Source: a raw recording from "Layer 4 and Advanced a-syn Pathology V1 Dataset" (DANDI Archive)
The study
Alpha-synuclein preformed fibrils (PFFs), which seed Lewy-like aggregates, were injected into mouse primary visual cortex (V1), and neuronal calcium was imaged there in vivo, in layer 4 at 3-6 months after injection and in another mouse line at a later stage.

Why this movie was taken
It is one of many runs in the collection, a spontaneous activity run in live Scnn1a-Cre:GCaMP8s mouse 1305, 3 months after injection. The file does not say whether this mouse got fibrils or was a control. Two-photon imaging of GCaMP8s, a calcium indicator mainly in layer 4 excitatory neurons; it brightens when they fire and does not label aggregates. Left: fluorescence, fixed contrast. Right: same field, rise above each pixel's 30th percentile in this clip (dF/F, black 0% to white +135%); fine speckle is noise, embossed edges are tissue motion. 150 frames, 0-59.6 s, an excerpt (raw frames 1470-2069 of 3000, 10 Hz) with 4 raw frames averaged per frame, so brief events are blurred. Frames were rigidly aligned and smoothed; bleaching is uncorrected. Depth and scale are not recorded; the view may be rotated or mirrored.

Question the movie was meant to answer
What spontaneous calcium activity do the labelled V1 neurons show, in which cells and when?

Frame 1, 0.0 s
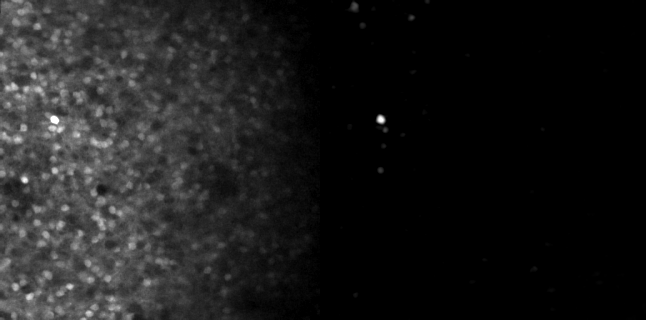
The tissue is living primary visual cortex, where Scnn1a-Cre directs GCaMP8s mainly to layer 4 excitatory neurons. These cells are known to receive thalamic input and excite one another locally, held in check by inhibitory interneurons that this line should leave largely unlabelled. When a neuron spikes, calcium enters through voltage-gated channels and the indicator brightens, then dims as the calcium is cleared. This spontaneous run asks which neurons fire, and whether alone or together. Fibril-seeded pathology could alter that balance, but this mouse's treatment is unknown and aggregates are not labelled.

At this moment the network is mostly quiet, with sparse firing and neuropil at or below its baseline. The somata are small, round and densely packed, as expected for layer 4, and the larger dark gaps among them are probably blood vessels, the smaller ones perhaps unlabelled cells. One neuron is strongly active, about 120% above its own baseline, so it is firing or has just fired; one frame cannot tell a single burst from continued spiking. A few neighbours and a small group near the edge of the field are only weakly raised. Many other bright cells show no dF/F rise, so their brightness reflects resting calcium or indicator level rather than current firing. Fluorescence fades across the field, so silence on the dim side is less certain.

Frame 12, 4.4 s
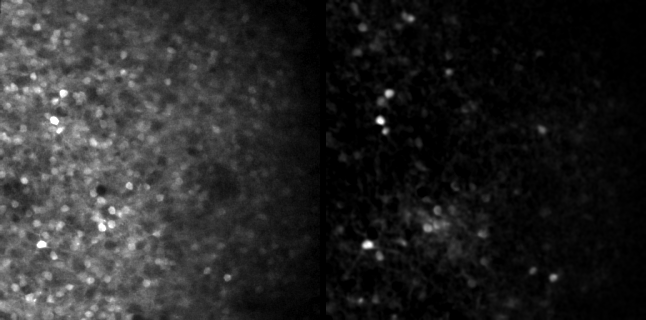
Activity spreads from one dominant neuron to a scattered set of layer 4 cells, which fire staggered rather than all at once. The first neuron stays at least 120% above baseline for the full 4.4 s. jGCaMP8 indicators were built for fast kinetics (PMC10060165), so a single brief burst should have faded and the cell is probably firing repeatedly; abnormally slow calcium clearance is less likely but not excluded. A nearby neuron climbs gradually from about 1 s. In another close pair, one cell peaks around 2.4-2.8 s and then dims, while its partner becomes strongly active only by 4.4 s, so adjacent cells have separate spike timing. A separate pair toward the dim side switches on together at 4.4 s.

A diffuse patch among the somata swells by 2.4 s, fades by 3.2-3.6 s and returns at 4.4 s with several cells inside it. This is probably neuropil, the labelled dendrites and axons, perhaps reflecting shared local or thalamic drive. A weaker rise spreads over the field at 4.4 s, the dim side included; the tissue has moved less than half a pixel and the somata keep their contrast, so network activity explains it better than a focus shift.

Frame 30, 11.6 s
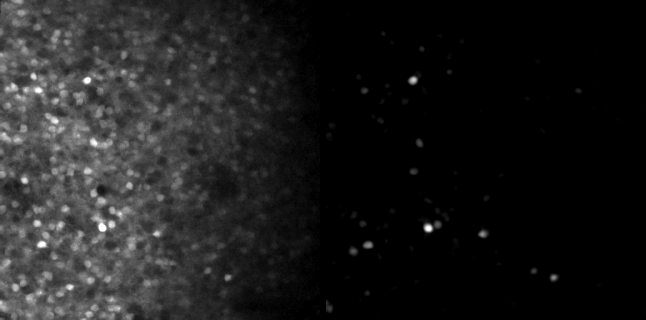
Activity passes from one small set of layer 4 cells to another, and the shared background drive subsides. The three brightest upper neurons fall from 4.4 s to a third of their level or less by about 8.4 s, probably as their firing tapers. Meanwhile, a cell inside the diffuse patch rises sharply by 5.6 s and stays far above baseline to 11.6 s, while its touching neighbour rises less, peaks near 6.4 s and then sinks. Small cells beside the patch peak at 6.8-7.2 s and dim, but a larger responder on its far side stays high until about 10.8 s, as does the late starter of the earlier close pair. Because some neurons recover within seconds while others stay high, repeated firing fits better than a general failure of calcium clearance.

The patch weakens after 8 s although its brightest soma stays active, so its glow is not simply that cell's blur, which supports a neuropil origin. A distant neuron jumps at 10.0-10.4 s while its neighbours rise far less. At 11.2-11.6 s the background falls by about 13% across the whole field, vessel shadows and dim side included, while bright somata keep their contrast. Reduced neuropil activity, or a common loss of light, fits this better than a focus shift.

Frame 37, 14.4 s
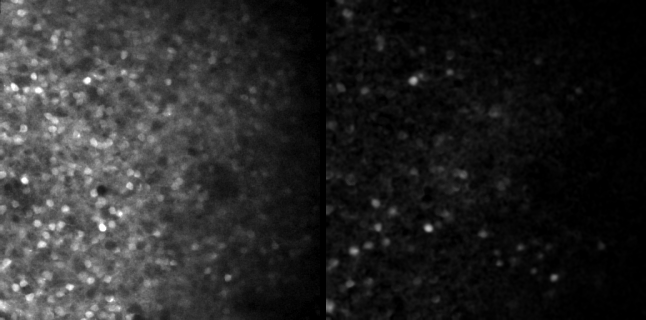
Activity passes gradually to new layer 4 cells as the earlier leaders wind down. The neuron that dominated at 11.6 s dims steadily but is still among the most active at 14.4 s, and its weakly raised neighbour nearly returns to baseline. GCaMP8s usually decays faster than this, so the dominant cell's firing is probably tapering rather than having stopped abruptly. In a nearby pair, one neuron fades while its partner brightens, overtaking it by about 14 s, which again shows separate spike timing among close cells. A distant neuron, by contrast, holds an almost level plateau, so not every earlier leader is declining.

Around that pair, several previously quiet neurons rise at 12.0-12.4 s, nearly together, and stay raised. Shared local or thalamic input could recruit such a cluster, but the movie cannot identify the source. The surrounding neuropil pulses weakly at 12.4 and 13.2 s, then climbs from 14.0 to 14.4 s. The ring-like cells that appear with this climb fit cytoplasmic GCaMP8s excluded from the nucleus: the tissue is almost still, displaced by less than 0.1 pixel from frame to frame, so weak shared activation explains them better than movement.

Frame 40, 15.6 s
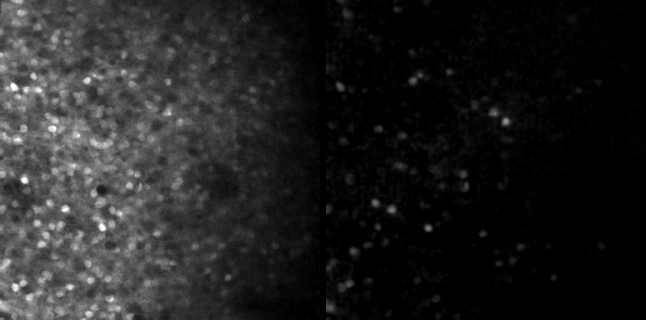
A brief surge of shared drive probably recruits a few new layer 4 cells and then subsides. At 14.8 s one neuron in the previously weak cluster jumps from about 40% to 85% above baseline within a single 0.4 s frame, and two close neurons in a distant part of the field switch on in the same frame. One of that pair strengthens further to 15.2 s while its partner dims, so a common start does not mean matched firing.

The jumping neuron also lights up a thin process, probably a dendrite filled with calcium by back-propagating spikes. The process fades by 15.6 s and the soma dims, as expected after a short burst, unlike the slow tapering of the earlier leaders, which continue to decline.

The neuropil peaks across the field with these onsets, about 9% above its usual level, and falls back by 15.6 s. The tissue stays still to about 0.1 pixel and the image keeps its sharpness throughout, so this pulse is better read as neuropil activity than as a focus shift.

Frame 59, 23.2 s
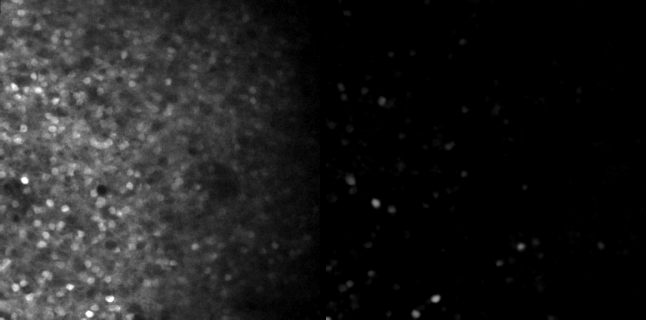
Activity shifts to a new group of layer 4 neurons while the former leaders fall silent. The close pair that led earlier dims to near baseline by 18.0 s. Two well-separated neurons on the dim side are both raised by 16.8 s and then fade slowly, one staying more active, so they may share input without firing equally. A neuron near the tissue edge of the field goes from modestly raised at 16.8 s to the strongest by 18.0 s, holds for several seconds, then declines as its neighbour builds up from about 20.8 s to a peak at 21.6 s. Local excitation could link them, but delayed shared input would look the same.

One neuron stays raised throughout, probably by repeated firing, while its neighbour dims by 16.4 s and partly recovers by 20-22 s.

The neuropil brightens at 16.8-17.2 s with little matching surge in most somata, and a weak local patch near the former pair glows at 21.6-22.0 s. At 22.8-23.2 s nearly everything dims together, by about 10% in neuropil and dim side alike, with bright somata keeping their contrast and the tissue almost still. A field-wide lull in neuropil activity, or a common loss of light, fits this better than a focus shift.

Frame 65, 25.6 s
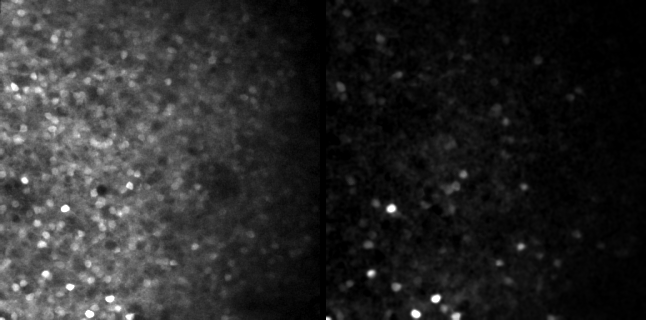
A new burst of activity recruits layer 4 neurons near one tissue edge of the field, ending the quiet at 23.2-23.6 s. Two close neurons at that edge strengthen from about 23.6-24.0 s, and a third joins by 24.8 s. Slightly farther in, two separated neurons rise sharply at 24.4 s and are strongly active by 24.8 s. The staggered but closely timed starts suggest shared input or local excitation, which the movie cannot separate.

The brightest inner neuron is the one that jumped at 14.8 s, and it again fills a thin process leaving the soma in the same direction, so this is probably its own dendrite carrying back-propagating spikes. The process dims by 25.6 s while the soma stays high, plausibly because thin dendrites clear calcium faster, or because firing has slowed. Its previously stronger neighbour fades as it rises, so refocusing cannot explain the change.

The neuropil brightens first around the active edge, then weakly and more widely by 25.6 s. The tissue does not move measurably during this rise, so shared drive is the likelier cause.

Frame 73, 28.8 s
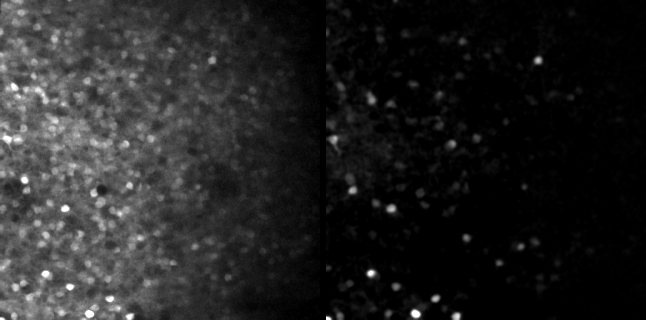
Firing broadens from the tissue-edge burst into a weak, widespread activation, then shifts to a new set of layer 4 neurons. From 26.8 to 27.6 s many scattered cells rise modestly as the neuropil brightens, peaking near 27.2 s at about 11% above its usual level, which suggests brief shared drive that leaves most cells only weakly responsive. The tissue is still during this pulse, so movement does not produce it. Between 27.6 and 28.0 s an isolated neuron on the dim side becomes strongly active, and by 28.4 s several cells across the field, some faint earlier, also strengthen. One of these fills a tapering process, probably a proximal dendrite, that is still raised at 28.8 s.

Neuropil around that cell stays raised while the rest of the tissue falls below baseline. With no tissue displacement at this time, local input outlasting the wider surge is the likelier reading.

The earlier burst breaks up unevenly: the brightest inner neuron loses about a third of its signal by 26.8 s and then plateaus, two edge cells fall to little more than half by 28.8 s, and another stays at the top of the scale, so spiking probably continues in only some of its members.

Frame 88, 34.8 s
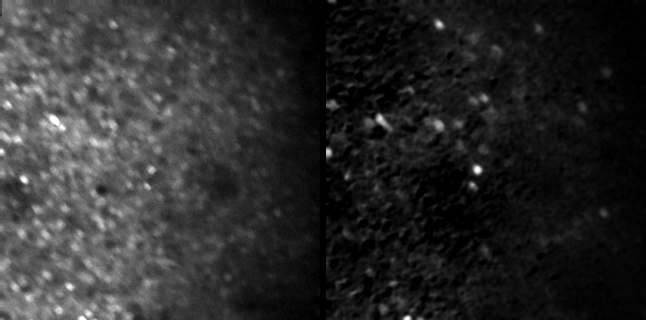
Activity leaves the tissue-edge group and moves to a band of layer 4 neurons deeper in the field. The edge cells and the isolated dim-side neuron fade between 29.6 and 32.8 s, probably as their firing ends. One inner neuron is strongly active from 30.4 s with a faint thin process, perhaps a dendrite, and declines over the next 2-3 s. As it fades, several neurons around it rise by 32.8 s, and one becomes dominant by 33.2 s. Farther along, one of a close pair leads at 31.6-32.8 s, then dims as its partner takes over and stays high to 34.8 s. Such handovers fit local excitation or staggered shared input, but do not show that one cell drives the next.

From 33.2 to 34.0 s a patch of neuropil stays raised around a different active cell in this band, not around the pair, while much of the remaining tissue falls below baseline. Localized drive could explain this, but from about 33 s the tissue jitters and bright somata lose contrast, so an uneven focus shift probably contributes. By 34.8 s motion stretches the somata, so the elongated dominant cell is not clear evidence of dendritic calcium, and its apparent dimming is uncertain.

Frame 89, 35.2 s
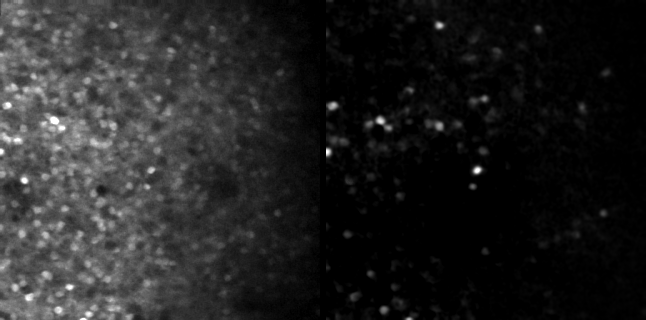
The same sparse set of layer 4 neurons stays active as the tissue settles, with no clear new wave of firing. Somata are round again at 35.2 s, and the elongated dominant cell resolves into a bright neuron touching a weaker, separate one. Its stretched shape at 34.8 s was therefore probably two neighbours smeared together by motion, not a calcium-filled dendrite. The bright neuron stays about a sixth below its level at 34.0 s even with its shape restored, so smearing alone may not explain the dimming: either its firing eased or it lies slightly out of focus.

In the close pair farther along, the partner stays far above baseline while the former leader weakens further, consistent with firing continuing mainly in one cell. Several modestly raised neurons are now distinct near two tissue edges of the field, but motion could have hidden them, so they may not have just started firing.

The neuropil falls to or below baseline almost everywhere while these somata stay raised. Shared drive may have subsided, but a drop this abrupt, as motion ends, could also be a focus shift, and bright somata have not yet regained their earlier contrast.

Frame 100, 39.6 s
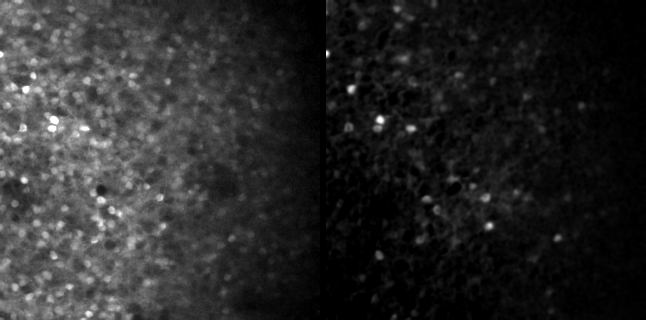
The layer 4 network quiets and then recruits a new scattered set of neurons, while one cell stays strongly active throughout. From 35.2 to 36.8 s most modestly raised somata fade, and in the close pair the brighter partner declines over about 2-3 s to match its weak neighbour, as expected when firing tapers. The dominant neuron instead climbs back from about 100% to 130% above baseline as the weaker cells touching it fade, so it is probably still firing repeatedly. A focus shift cannot be the whole cause of the quieting, but somata across the field have lost contrast while the dim side brightens, so it probably deepens it. A small group near another edge of the field is modestly raised at 37.6-38.4 s, so the lull is not complete.

At 38.8 s a neuron near the tissue edge rises and another deeper in the field strengthens. By 39.6 s more have joined, including a previously dark cell touching the dominant neuron, a nearby cell that had been faintly raised since about 37.2 s, and a small cluster deeper in. Some appear as rings, consistent with cytoplasmic GCaMP8s excluded from the nucleus. The neuropil brightens with these onsets, suggesting shared drive, but motion texture makes the faintest cells uncertain.

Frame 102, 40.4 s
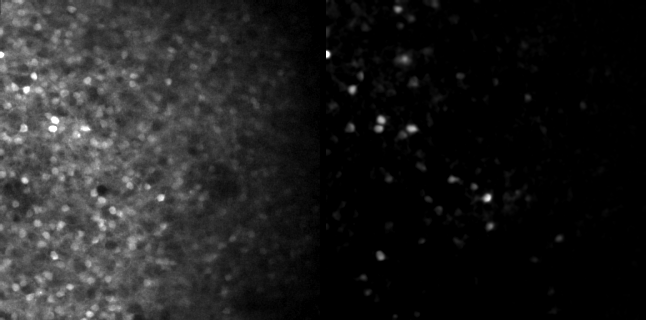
Firing shifts among the recently recruited layer 4 neurons while the shared drive probably subsides. In the deeper cluster, one neuron brightens sharply by 40.0 s to become the strongest there and stays high at 40.4 s. The neuron that had led this cluster dims to about half, and two ring-like cells on the other side fade, so a burst probably continues in only some members.

The long-dominant neuron finally weakens, losing about a third of its signal by 40.4 s, while the cell touching it, already active at 39.6 s, holds its level, so the two end up similar. The decline of one beside a steady neighbour argues for separate spike trains rather than refocusing. A third nearby cell stays strongly raised, and a weak neighbour emerges beside it.

Neuropil falls to or below baseline at 40.4 s as the motion texture clears, by a similar 7-10% on the bright and dim sides, while bright somata regain contrast. That fits reduced input, or a common loss of light, better than a loss of focus, although refocusing onto the somata could sharpen the change. Several faint cells remain distinct through it, supporting genuine calcium rises rather than motion artefacts.

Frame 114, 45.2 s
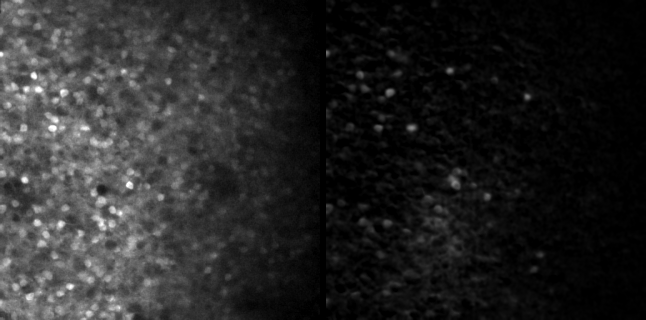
The layer 4 network quiets over about 2 s, then a partly different set of neurons and a local patch of neuropil become active. By 42.8 s the deeper cluster's dominant neuron has lost about two-thirds of its signal and the adjoining pair has weakened, probably as firing tapers. The third neuron near that pair stays the strongest until 44.0-44.4 s, which suggests continued spiking. The background sinks by 15-18% at 42.0-42.8 s, alike in neuropil, vessel shadows and the dim side, while the somata stand out more sharply than before. That argues against a focus shift and fits a deep lull in neuropil activity or a common loss of light, such as a blood-volume change.

From 43.6 s, a ring-like neuron beside the old cluster lights up and strengthens to 45.2 s, as the former leader there levels off near a third of its peak. Two separated neurons elsewhere build up, while an isolated dim-side neuron peaks at 43.2-43.6 s and then weakens. These differing trends point to real changes in firing.

The diffuse patch near the new ring-like neuron appears at 43.6 s, weakens, and returns larger by 44.8 s, in the same place as the patch at 4.4-8 s. A repeatedly driven local circuit would explain this, although motion texture makes its strength and the faintest cells uncertain.

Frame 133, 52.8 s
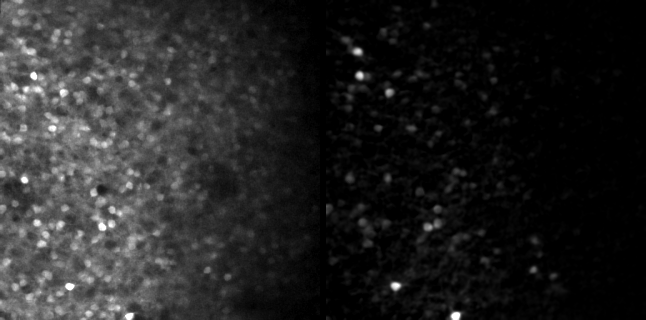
Activity moves through two successive groups of layer 4 neurons as local drive shifts location. The neuropil patch weakens by 46.4 s and the ring-like neuron fades with it. By 47.6 s a close pair and a separate small group toward the dim side have switched on, with neuropil brightening around and below them. The group includes the two neurons that switched on together at 14.8 s, so they probably share an input or a connection. Local synaptic input seems to have moved to another part of the network. The group mostly fades by 50.4 s as the neuropil subsides, though motion from about 47 to 50 s makes the exact decline uncertain.

A different, widely scattered set then takes over. One neuron near an edge of the field is strong by 48.4-48.8 s and remains raised. The third member of the earlier tissue-edge burst, beside a probable vessel, becomes dominant by 51.6 s, and at least two more cells join by 52.8 s. A neuron active at 45.2 s but nearly silent in between fires again, so cells can be re-recruited within seconds. These strong somata stand out against near-baseline neuropil, which favours sparse bursting over a field-wide surge or refocusing.

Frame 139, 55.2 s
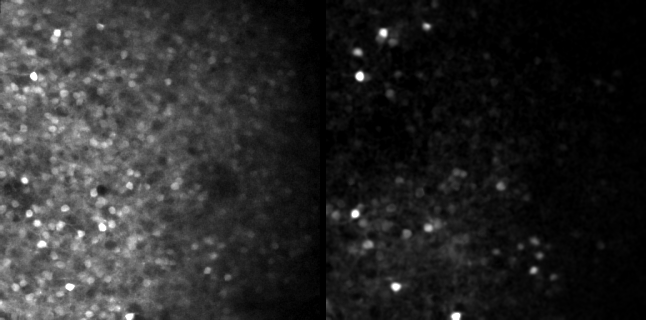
Layer 4 activity keeps its strongest members while recruiting new ones at staggered times. Three widely separated neurons already active at 52.8 s stay far above baseline to 55.2 s, probably through repeated firing, while two neurons near one of them dim, one to less than half its level.

Another neuron appears at 53.6 s and climbs over about 1.2 s to become one of the strongest, although the cells beside it stay much weaker. This stepwise rise suggests that spikes accumulated calcium faster than it was cleared. Near a different edge of the field, one neuron is modest from 53.6 s and jumps by 54.8 s, as a second some distance away also becomes strong. Their near-coincident rise could reflect shared input, but chance is possible.

A close, modestly raised pair peaks around 54.0-54.4 s and fades, while a broad patch of neuropil nearby strengthens towards 55.2 s. It grows as the tissue becomes still and does not reach the opposite half of the field, which favours local activity over a focus shift. It overlaps the patch of 4.4-8 s, and the soma that led there then is active again, with other strong cells in or beside the patch. The glow may therefore come from the axons and dendrites of firing neurons as well as from synaptic input.

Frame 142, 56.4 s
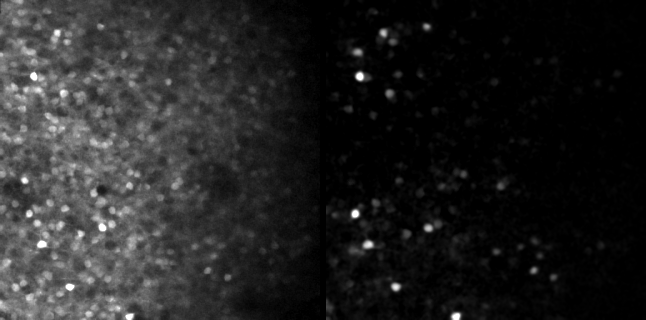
The layer 4 network keeps its strongest neurons active and adds a few more as the local drive subsides. Several widely separated cells hold far above baseline throughout, so they are probably still firing repeatedly. Meanwhile, one modestly raised neuron climbs steadily over 1.2 s to join the strongest; it also fired strongly at 4.4-11 s, so the earlier local group is partly re-recruited. Another, near the upper active group, had dimmed to about a third above baseline and brightens again by 56.0-56.4 s. A member of that same group dims steadily after 55.2 s, probably as its firing tapers, so nearby cells again follow separate spike trains.

The neuropil patch that strengthened towards 55.2 s fades over the next second, and by 56.4 s background across the field is at or below baseline. Reduced synaptic input could explain this; the tissue stays still and the somata keep their contrast, so a focus shift is unlikely. Some somata also gain signal while the background falls, which refocusing would not produce. A faint cell that becomes distinct at 56.0 s and remains through the drop is probably also newly active.

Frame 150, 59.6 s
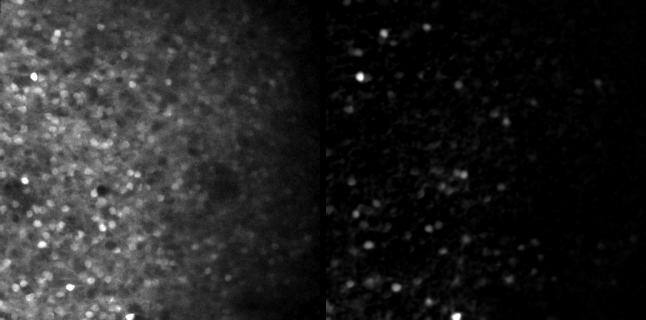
Most of the strongest layer 4 neurons wind down over about 3 s while a new local group is recruited, so activity again moves on. One of the brightest cells loses about 60% of its signal from 56.8 s, another fades more slowly, and two members of the upper group dim, probably as firing tapers. Two neurons, one in that group and one at the tissue edge, stay far above baseline, so a focus shift alone cannot explain the decline.

A weak adjoining pair deeper in the field strengthens by 58.4 s as nearby neuropil brightens, and small cells beside it become distinct by 59.2 s, suggesting local synaptic drive. Meanwhile a thin branching process lights up at 57.6-58.4 s without a clearly active soma, probably a dendrite of a neuron outside the plane. By 59.2 s the dim-side pair that switched on together at 14.8 s and 47.6 s brightens once more, then weakens slightly; this repeated pairing suggests shared input or a connection. Motion texture leaves the faintest cells uncertain.

The clip thus ends as it ran: sparse, staggered firing with brief shared drive that is sometimes local and sometimes widespread.

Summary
Layer 4 excitatory neurons receive thalamic and local input, and their spikes admit calcium that brightens GCaMP8s. Here they fired sparsely throughout, with activity passing among changing small sets: of 110 cells active at some time, about 5 exceeded +50% at once, 18 at most (27.2 s). One neuron dominated at 0-4.4 s, followed by staggered recruitment around a neuropil patch (4.4-11.6 s) and new clusters at 12-15 s. A brief, more shared onset came at 14.8 s. After a lull near 23 s, a tissue-edge group became active (23.6-25.6 s), then many cells rose weakly as neuropil brightened around 27.2 s. Firing moved deeper by 32-35 s; one cell there stayed strong until about 40 s while its neighbours faded. Further sets and local neuropil patches followed at 38.8-41, 43.6-48 and 51-59.6 s. Close neighbours often changed in opposite directions, so they carried separate spike trains, although cells near each other were on average weakly correlated. Neuropil surges suggest intermittent shared drive; motion and focus shift confound mainly 29-40 and 43-53 s.

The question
The movie answers this partly. Labelled neurons show sparse, asynchronous calcium rises lasting from about a second to several seconds, scattered across the field, with occasional loosely grouped onsets and no field-wide synchronous burst of strong somatic firing. The single strong cell at 0.0 s, the scattered cells at 15.6 s and the different strong set at 59.6 s show this best. The frame at 45.2 s adds local neuropil activity; 34.8 s shows strong cells but also motion. Individual spikes, brief events and faint cells cannot be resolved, and the dim side is undersampled. Treatment is unknown, so nothing here can be attributed to fibrils or aggregates.

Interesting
1. The neuron dominant at 0.0 s leads again at 33-40 s, at the same place in the tissue, and holds high for seconds. It could be an especially excitable or well-connected cell; slow calcium clearance is less likely. Identity is fairly sure, cause unsure. Whole-session traces and targeted electrical recording would test this.

2. Some groups return. Two close dim-side neurons brighten together at 14.8, 47.6 and, more weakly, 59.2 s, and a neuropil patch reappears in overlapping tissue at 4.4-8, 45.2 and 55.2 s, twice with some of the same somata. A shared input or recurrent subnetwork could explain this; so could chance in one minute. Confidence is moderate. Longer recordings, or stimulating single cells optically, would test it.

3. The two largest neuropil surges (14.8 and 27.2 s) came with the tissue almost still, and neuropil level did not track lateral movement over the clip. Deep whole-field dips (0.0, 11.6, 22.8-23.6 and 42.0-42.8 s) left soma contrast intact, and similar dips occur in another run of this mouse and in another mouse. Coherent neuropil fluctuations are known in V1 (PMC5519560), but blood volume or collected light could also change. Confidence is low to moderate. Pupil and running records with a calcium-insensitive reference channel would separate these.

